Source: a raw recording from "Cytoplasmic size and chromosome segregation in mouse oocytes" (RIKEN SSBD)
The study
The authors artificially halve or double the cytoplasm of mouse oocytes, film them alongside controls, and test whether cytoplasmic size affects the spindle and chromosome behaviour in meiosis I.

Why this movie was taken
It is one of many recordings made to compare oocytes of different cytoplasmic size. Whether this one is halved, doubled or control was not recorded. Left panel: fluorescence, a maximum projection of 11 planes 4 µm apart; the archive names no markers, but green (EGFP channel) is probably spindle microtubules and magenta (mCherry channel) probably chromosomes. Right panel: transmitted light, middle plane only. Each panel covers 53 µm (0.119 µm per pixel), so part of the cell can lie outside the field. 161 frames, about 5.17 min apart, 0 to 826.9 min; the stage at the first frame is not recorded. 32 frames are missing and black. Whole-field jumps are probably the microscope re-centring. Images are smoothed, with gamma 0.8 and one fixed contrast per channel; bleaching is uncorrected, and a weak channel can show mostly background.

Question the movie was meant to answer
How do the green and magenta signals change in shape, arrangement and position over time in this oocyte, and does the cell divide during the recording?

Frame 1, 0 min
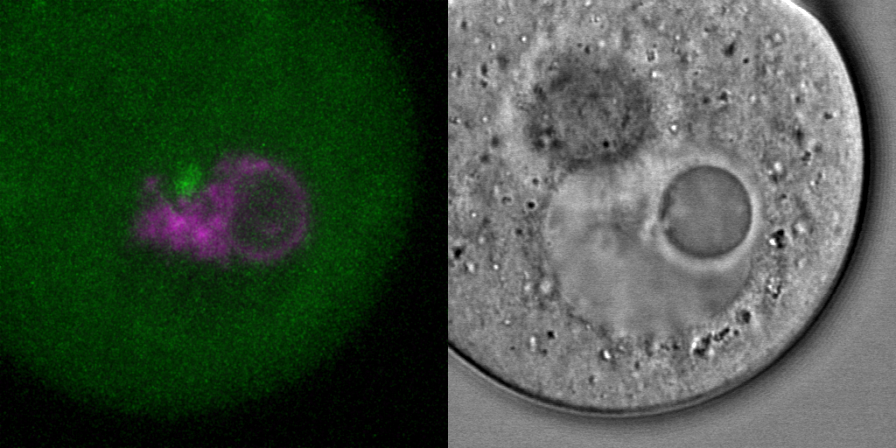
A fully grown mouse oocyte waits in prophase I with paired, recombined chromosomes in a large nucleus, the germinal vesicle. When CDK1 activates, the nuclear envelope breaks down. Because mouse oocytes lack centrioles, acentriolar microtubule-organizing centres (MTOCs) and chromatin-driven assembly then build a spindle, which normally aligns the bivalents, moves to the cortex and expels half of them in a small polar body. The study asks how this works when cytoplasm is halved or doubled, since volume sets both the supply of spindle components and the dilution of nuclear contents.

This oocyte has not yet built a spindle. Its nucleus persists as a clear region about 24 µm wide, excluding granules and still holding a nucleolus about 11 µm across, so the envelope is probably intact or only about to fail. The presumed chromatin rims the nucleolus and spreads beside it in an unresolved mass, resembling the surrounded-nucleolus state of meiotically competent oocytes. The tubulin-like signal is mostly diffuse, consistent with largely unpolymerized protein, except for one focus at a notch in the chromatin, probably a perinuclear MTOC. The dark body touching the nucleus, about 15 µm across, could be an organelle cluster, or a vacuole or droplet seen out of focus through overlying granules. The visible curvature fits a diameter of about 58 µm, which would suit a halved oocyte, but much of the cell lies outside the field.

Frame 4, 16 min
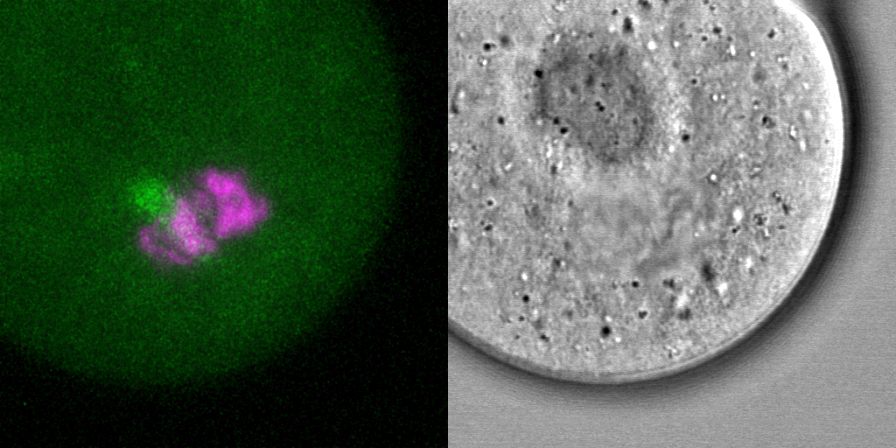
The oocyte has gone through nuclear envelope breakdown and entered meiosis I. At 5 min the nuclear region is still clear but its border is blurring, and the nucleolus has shrunk from about 11 to 9 µm; the chromatin ring shrinks with it, so this is not just a focus change. By 10 min the nucleolus and the clear zone are gone, leaving a mottled region, presumably where nuclear contents mix with cytoplasm. CDK1 probably drives both disassemblies.

The presumed chromosomes lose the perinucleolar ring and gather into a brighter clump, from about 21 to 16 µm across, consistent with condensation. The tubulin-like focus is weak at 5–10 min, then enlarges by 16 min and spreads over part of the chromatin, probably as MTOCs and chromatin-generated RanGTP promote microtubule growth. No bipolar spindle is evident yet.

The dark body survives envelope breakdown, so it is not part of the nucleus. Its outline is sharp and smooth at 10 min and granular again at 16 min, as expected if a droplet or vacuole passes in and out of focus behind granules.

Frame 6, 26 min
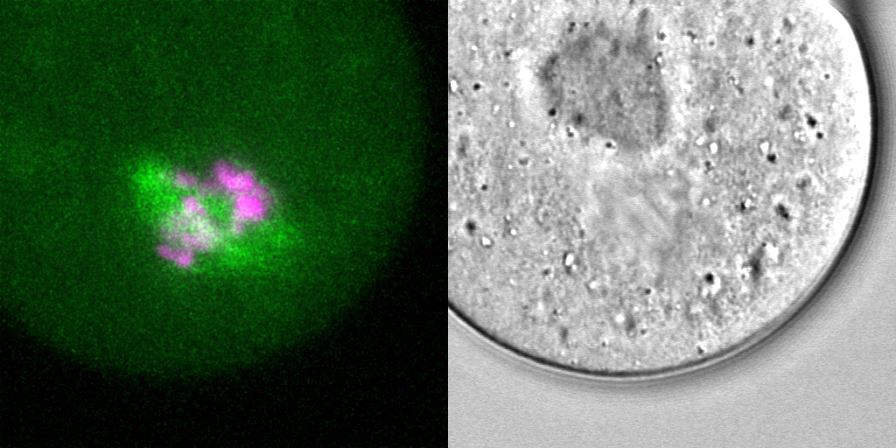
The oocyte is now assembling microtubules all around its chromosomes. At 21 min the first tubulin-like focus is brighter and drawn out toward the chromatin, and a faint second patch has appeared on the opposite side. By 26 min microtubules pass between the chromosomes and the second patch has grown into a fibrous mass, giving a continuous array about 21 µm long. A second MTOC could seed that patch, or RanGTP around the chromatin could nucleate it; the frames cannot separate these. The two unequal ends do not yet prove a bipolar spindle. In transmitted light, fine streaks cross the granule-poor area, as expected if microtubules exclude organelles.

The chromosomes break up from a continuous clump into distinct lumps, consistent with further condensation and individual bivalents being pushed outward by the growing microtubules, as in the early prometaphase belt described in other mouse oocytes.

The dark body looks irregular again, with granules over it. This does not settle its nature, since a sphere out of focus behind granules would look the same.

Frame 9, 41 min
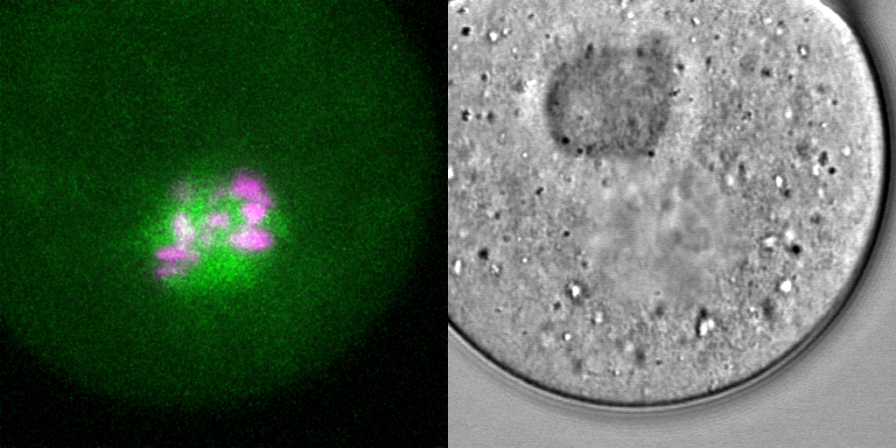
The oocyte is remodelling its elongated microtubule array into a rounder mass, resembling the "microtubule ball" that precedes bipolarity in other mouse oocytes. The two unequal ends lose their prominence: the patch on the first-focus side is still compact at 31 min but fades into the array by 36 min, while the opposite mass stays strongest. By 41 min the array is about 15 µm across in both directions, so those ends were not stable spindle poles. MTOC fragmentation and redistribution could produce this, but so could the array tilting toward the viewer, since the projection hides depth.

The chromosomes stay as separate lumps, mostly near the array's edges, with a few appearing central. This supports outward pushing by microtubules, although central lumps may lie above or below the array. They show no alignment on a plate, and the assembly makes no clear move toward the cortex. The granule-poor zone persists around it but loses its streaks, consistent with less parallel microtubules or a changed focus.

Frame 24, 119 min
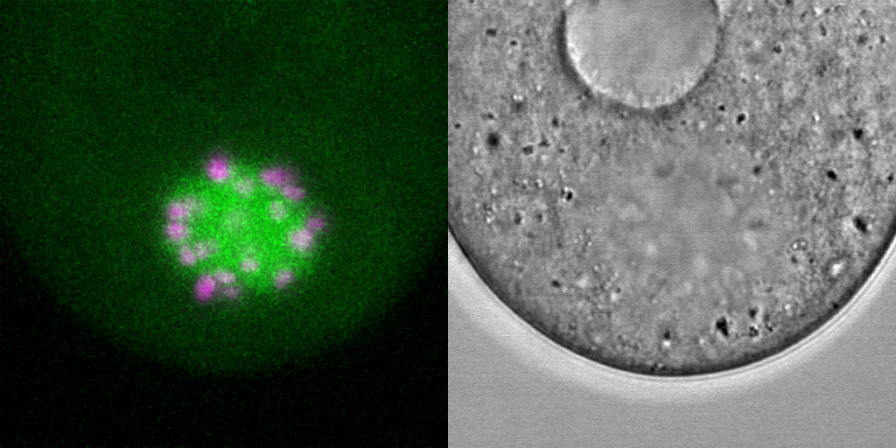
The oocyte has enlarged its microtubule array while the chromosomes moved to its outside, an arrangement resembling the prometaphase belt described in other mouse oocytes. By 67 min the bivalents, now compact separate lumps, form a ring about 15 µm across. The ring is about 18 µm wide by 93 min and changes little afterward, while the tubulin-like signal inside becomes denser and fills the centre. Continued polymerization probably drives this growth, with microtubules and their motors pushing chromosome arms outward.

The nearly empty centre of the ring at 93–103 min favours a belt seen along the future spindle axis over a shell, which would project chromosomes across the middle. At 119 min several lumps lie inside the outline, so the belt may be tilting or bivalents moving inward. Neither two poles nor a plate is evident. The whole assembly has begun to shift, however: the chromosomes' centre goes from about 20 to 16.5 µm from the nearest cortex and from about 16 to 24 µm from the dark body. This could be early migration, although rolling of the oocyte could also shorten the projected distance.

The dark body now appears as a smooth, clear sphere about 18 µm across, its contrast inverting as the focus shifts. A droplet or vacuole therefore fits best.

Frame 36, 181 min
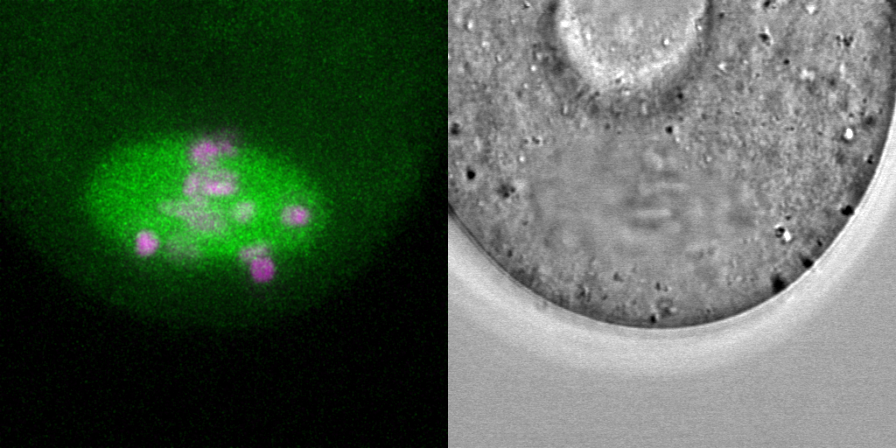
The oocyte is turning its microtubule mass into an elongated, spindle-like array as most bivalents gather near its middle. At 129 min a chromosome-free microtubule bulge appears on one side and is a broad lobe by 140 min, while the chromosomes remain in the other half. By 160 min microtubules extend past the chromosomes at both ends. Length rises from about 19 µm at 119 min and levels off near 28 µm, while width stays near 15–16 µm, so the array lengthens without narrowing. Kinesin-5 sliding and MTOC sorting probably drive this elongation, as known in other mouse oocytes, but tilt of the array into the image plane could contribute.

By 181 min many bivalents form a loose transverse band, with one lagging near each end and one at the edge. This is probably early congression; turning the belt seen end-on earlier to side view would also make a band. Central streaks run along the axis in transmitted light, fitting microtubule bundles or stretched bivalents. The ends stay broad and rounded.

The array also moves broadside toward the cortex: the chromosomes' centre goes from about 16.5 to 13 µm from it within the hour. In other mouse oocytes formin-2-dependent actin starts such migration [PMC6959240]. It probably acts here too, though rolling of the oocyte could mimic part of the approach.

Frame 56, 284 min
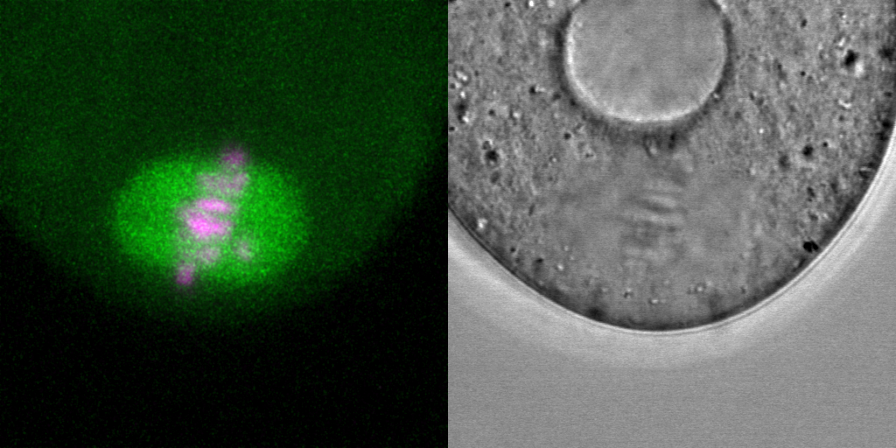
The oocyte has completed most of its chromosome congression and now holds a metaphase-like plate across a barrel-shaped spindle. The two bivalents that sat near the ends at 181 min are gone from there by 217 min, which supports real congression over a simple turn of the belt. Alignment then tightens slowly: one bivalent is off the plate at 248 min, and one still lies slightly aside at 284 min, while others sit at the plate's outer rim. Chromokinesins, CENP-E and maturing kinetochore attachments probably drive this. In transmitted light, stacked bars along the spindle axis fit bivalents stretched between the poles.

The spindle shortens from about 28 to 25 µm by 217 min, then to roughly 24 µm, with width near 15–16 µm. Kinetochore tension or pole focusing could cause this; tilt is less likely, since it would broaden the plate.

The poles remain broad, and the spindle lies beside the cortex without clear pole-first migration. No chromosomes separate and no polar body forms.

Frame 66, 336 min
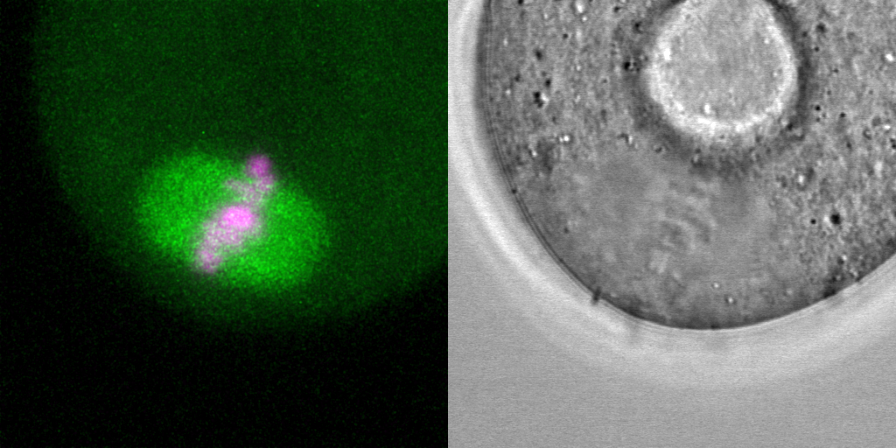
The oocyte is holding metaphase I while the last stragglers join the plate. At 295 min one bivalent still sits well toward one pole. It has moved closer by 300 min, and by 310 min the bivalents form one narrow band across the spindle. At 326 min a lump sits slightly to one side of the rim, then merges back by 336 min, as expected if kinetochore pulling and correction of attachments continue. Some bivalents stay at the outer rim, one protruding past the microtubules, which fits outward pushing on chromosomes in a broad-ended spindle.

The spindle stays near 24 µm long, so assembly and disassembly are roughly balanced. Its axis turns by about 20°, but the droplet and a cortical granule shift around it in the same direction, so the oocyte is probably rolling, rather than the spindle reorienting.

Neither pole clearly nears the cortex, and no bivalents split. APC/C probably remains too weakly active to trigger separase, about 5.4 h after envelope breakdown.

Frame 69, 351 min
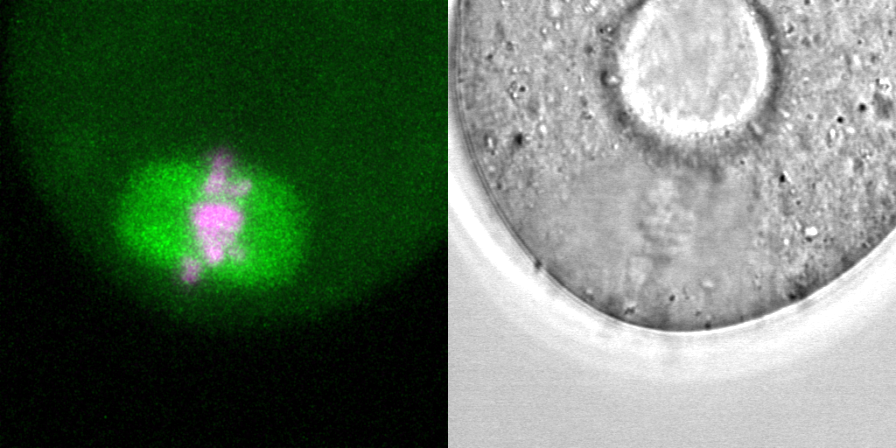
The oocyte remains in metaphase I, with its bivalents still jostling on a formed plate. At 341 min the band spreads at one end into small lumps either side of the equator. It draws back into a column by 346 min, then thickens at its centre by 351 min. Unequal kinetochore pulling and turnover of attachments probably drive these small movements. Bars lying along the spindle axis stay clearest at 346 min, consistent with bivalents still held under tension. One bivalent at the rim keeps protruding beyond the microtubules, while the one at the opposite rim dims, perhaps by turning out of focus or partly out of the imaged depth.

The spindle keeps its length, near 24 µm, and broad poles. The plate swings by about 18° between 336 and 351 min, but the spindle axis turns by only about 8°, so the plate goes from slightly skewed to nearly perpendicular to the axis. The bivalents are therefore mostly repositioning on the spindle, rather than the spindle turning through the cytoplasm. Neither pole gains on the cortex, and no homologues separate.

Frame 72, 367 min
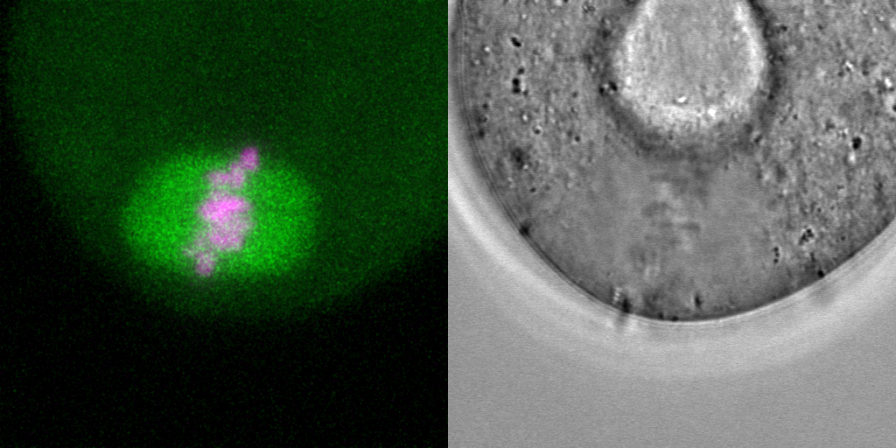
The oocyte is still in metaphase I, its bivalents shifting within a spindle that otherwise holds steady. At 357 min the bivalents lie in a slanted column. By 362 min they draw into a straighter one, with bars along the spindle axis in transmitted light that fit stretched bivalents. By 367 min the bivalents at the two rims sit to opposite sides of the equator, so the plate is skewed by roughly 20° against the spindle axis. The axis has swung about 10° further in the direction it took from 336 to 351 min, almost undoing its turn of 284–336 min, and the droplet shares about half of this swing. The turning therefore looks like slow rocking, partly of the whole oocyte, not sustained reorientation. Broad poles with loosely focused microtubules may let each bivalent shift semi-independently, though tilt in depth could add to the skew.

The rim bivalent beside the droplet, faint at 351 min, is distinct again, supporting a temporary depth change. Spindle length stays near 23 µm, neither pole gains on the cortex, and no homologues separate, so there is still no sign of anaphase.

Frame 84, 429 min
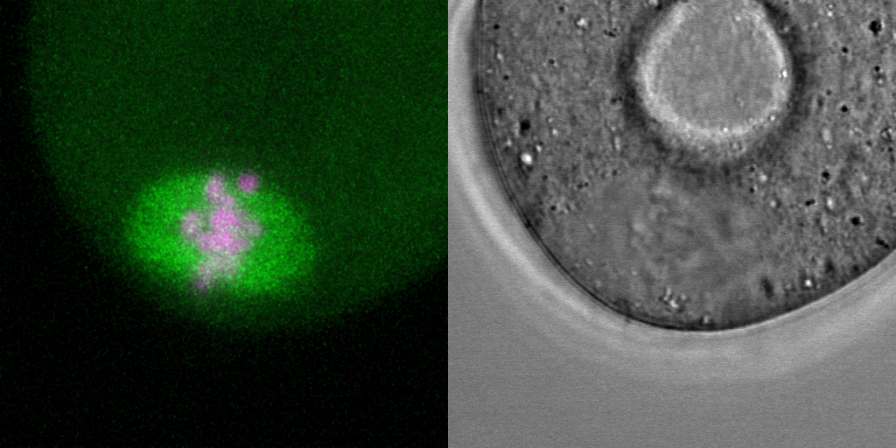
The oocyte still holds metaphase I, but its spindle seems to tip in depth and then swing back, so the plate is seen partly face-on for a while. Between 377 and 398 min the narrow column of bivalents opens into a scatter of separate lumps. The spindle's apparent length falls from about 23 to 19–20 µm by 419 min, while its width changes little. By 429 min the spindle is again about 23 µm long and the bivalents are drawn closer together. This reversible, joint change fits tilt better than spindle collapse, as do the rounded, loop-like profiles that replace axial bars in transmitted light. The plate stays looser than at 377 min, however, so some real misalignment or residual tilt is possible.

The spindle's in-plane axis also swings by roughly 30° from 388 to 429 min while the droplet hardly moves around it, favouring rotation within the cytoplasm, perhaps driven by actin or cytoplasmic flow. No homologues separate about 7 h after envelope breakdown, so APC/C is probably still restrained.

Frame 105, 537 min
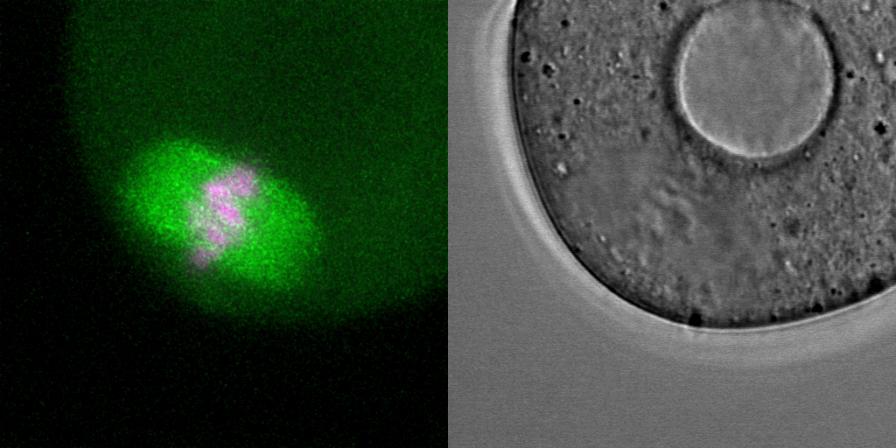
The oocyte restores a tighter metaphase I plate but still does not enter anaphase. From 434 to 501 min its bivalents stay in a compact but loose clump of separate lumps, with one at the rim beside the droplet, while the spindle holds at about 21–23 µm. At 517 min another bivalent sits at the rim well toward one pole. By 537 min they form a narrow, slightly slanted column, and the apparent spindle length has risen from about 22 to 25 µm with little change in width. Tilt back into the image plane probably accounts for much of this, though real congression of the rim bivalent may contribute. Long bars running along the axis at 517 min, shorter by 537 min, fit bivalents stretched by kinetochore pulling.

Between 501 and 537 min the spindle axis turns by about 12°, half of it shared with the droplet, so some of this is the oocyte rolling. The pole nearest the cortex stays about 5 µm from it, with no sign of pole-first migration. About 8.8 h after envelope breakdown, no homologues have separated. Lingering spindle-checkpoint restraint of APC/C is a plausible cause; in other work, larger cytoplasm dilutes checkpoint signals [PMC12800424], so a small oocyte might hold the checkpoint more firmly, but this cell's size class is unconfirmed.

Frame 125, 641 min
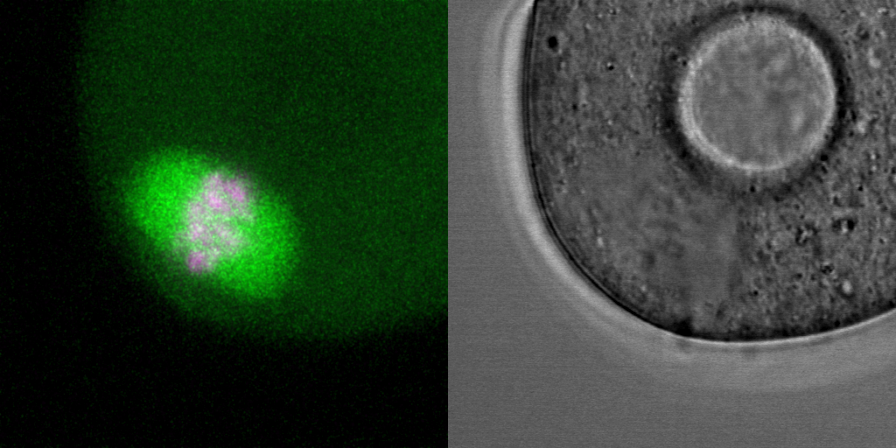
The oocyte still holds metaphase I, but its plate opens out and stays open. At 574 min the bivalents form a narrow, slanted column. By 589 min they spread sideways, and by 625 min they form an oval of separate lumps about 12 by 8 µm, which persists at 641 min. The spindle's apparent length falls from about 25 to 22–23 µm with little change in width, and axial bars give way to a mottled texture in transmitted light. As at 377–429 min, these joint changes best fit a spindle tipping in depth, showing the plate partly face-on. Real loss of alignment during a long metaphase could contribute.

One bivalent remains at the rim nearest the cortex, at the microtubules' edge. The lumps do not sort into two poleward groups, so this is not anaphase. The upper pole lies near the cortex but makes no convincing further approach. About 10.5 h after envelope breakdown, the oocyte is probably delayed or arrested, perhaps by checkpoint restraint of APC/C, although imaging stress is also possible.

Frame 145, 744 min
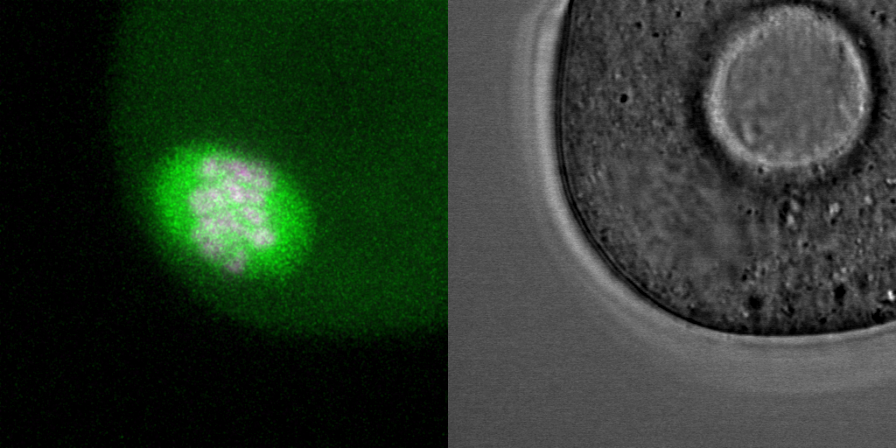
The oocyte remains in a metaphase-like state, but its bivalents are spread more widely across the spindle. Between 641 and 656 min the isolated bivalent at the rim nearest the cortex becomes part of a scatter of separate lumps. By 693–708 min this is roughly round, about 12–13 µm across, and by 744 min it is narrower along the spindle axis, though still no tight plate. The spindle's apparent length falls from about 23 to 20 µm by 672 min, then fluctuates between about 20 and 21.5 µm, while its width stays near 15–16 µm. Rounded profiles replace axial bars in transmitted light.

Tilt of the plate toward the viewer still explains these joint changes best, since most of the shortening comes within about half an hour and then stops. Because the open view has now lasted over two hours, some real spindle shortening and loosened alignment cannot be dismissed; the projection cannot separate them.

The lumps form no two poleward groups, and the pole stays about 5 µm from the cortex. About 12 h after envelope breakdown, past the usual time of first polar body extrusion in mouse oocytes, prolonged metaphase I arrest is increasingly likely, probably with APC/C still restrained.

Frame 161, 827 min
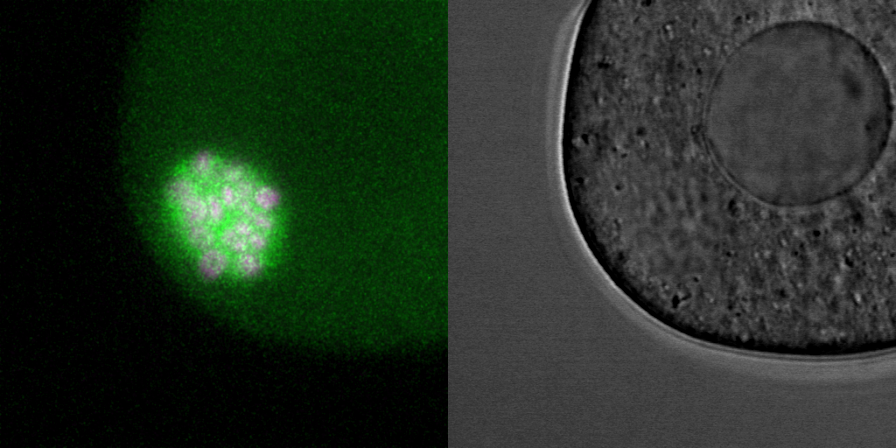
The oocyte ends the recording still in a metaphase I-like state, its spindle apparently turned well toward end-on. By 770 min the microtubules beyond the bivalents have shortened at both ends, and by 827 min the apparent length has fallen from about 21 to 17–18 µm while the width stays near 15 µm. The bivalents spread over a disc nearly as wide as the spindle, about as broad as the earlier side-on plate was long. Several at the rim look like small rings, probably bivalents viewed along their stretched axis. Together these favour tilt over real shortening, although partial collapse into a ball of scattered chromosomes cannot be excluded.

The droplet hardly shifts relative to the cortex, but it lies almost on the line about which the spindle would be tipping. A roll of the whole oocyte around that line would leave it in place, so spindle rotation and cell rolling cannot be separated here, and any pole approach in depth would be hidden. The droplet itself widens from about 19.5 to 22 µm, possibly by swelling, as the focus also shifts.

No homologues visibly separate and no polar body appears in view about 13.6 h after envelope breakdown. This oocyte therefore built a spindle and aligned its bivalents but did not divide during the recording, probably with APC/C still restrained.

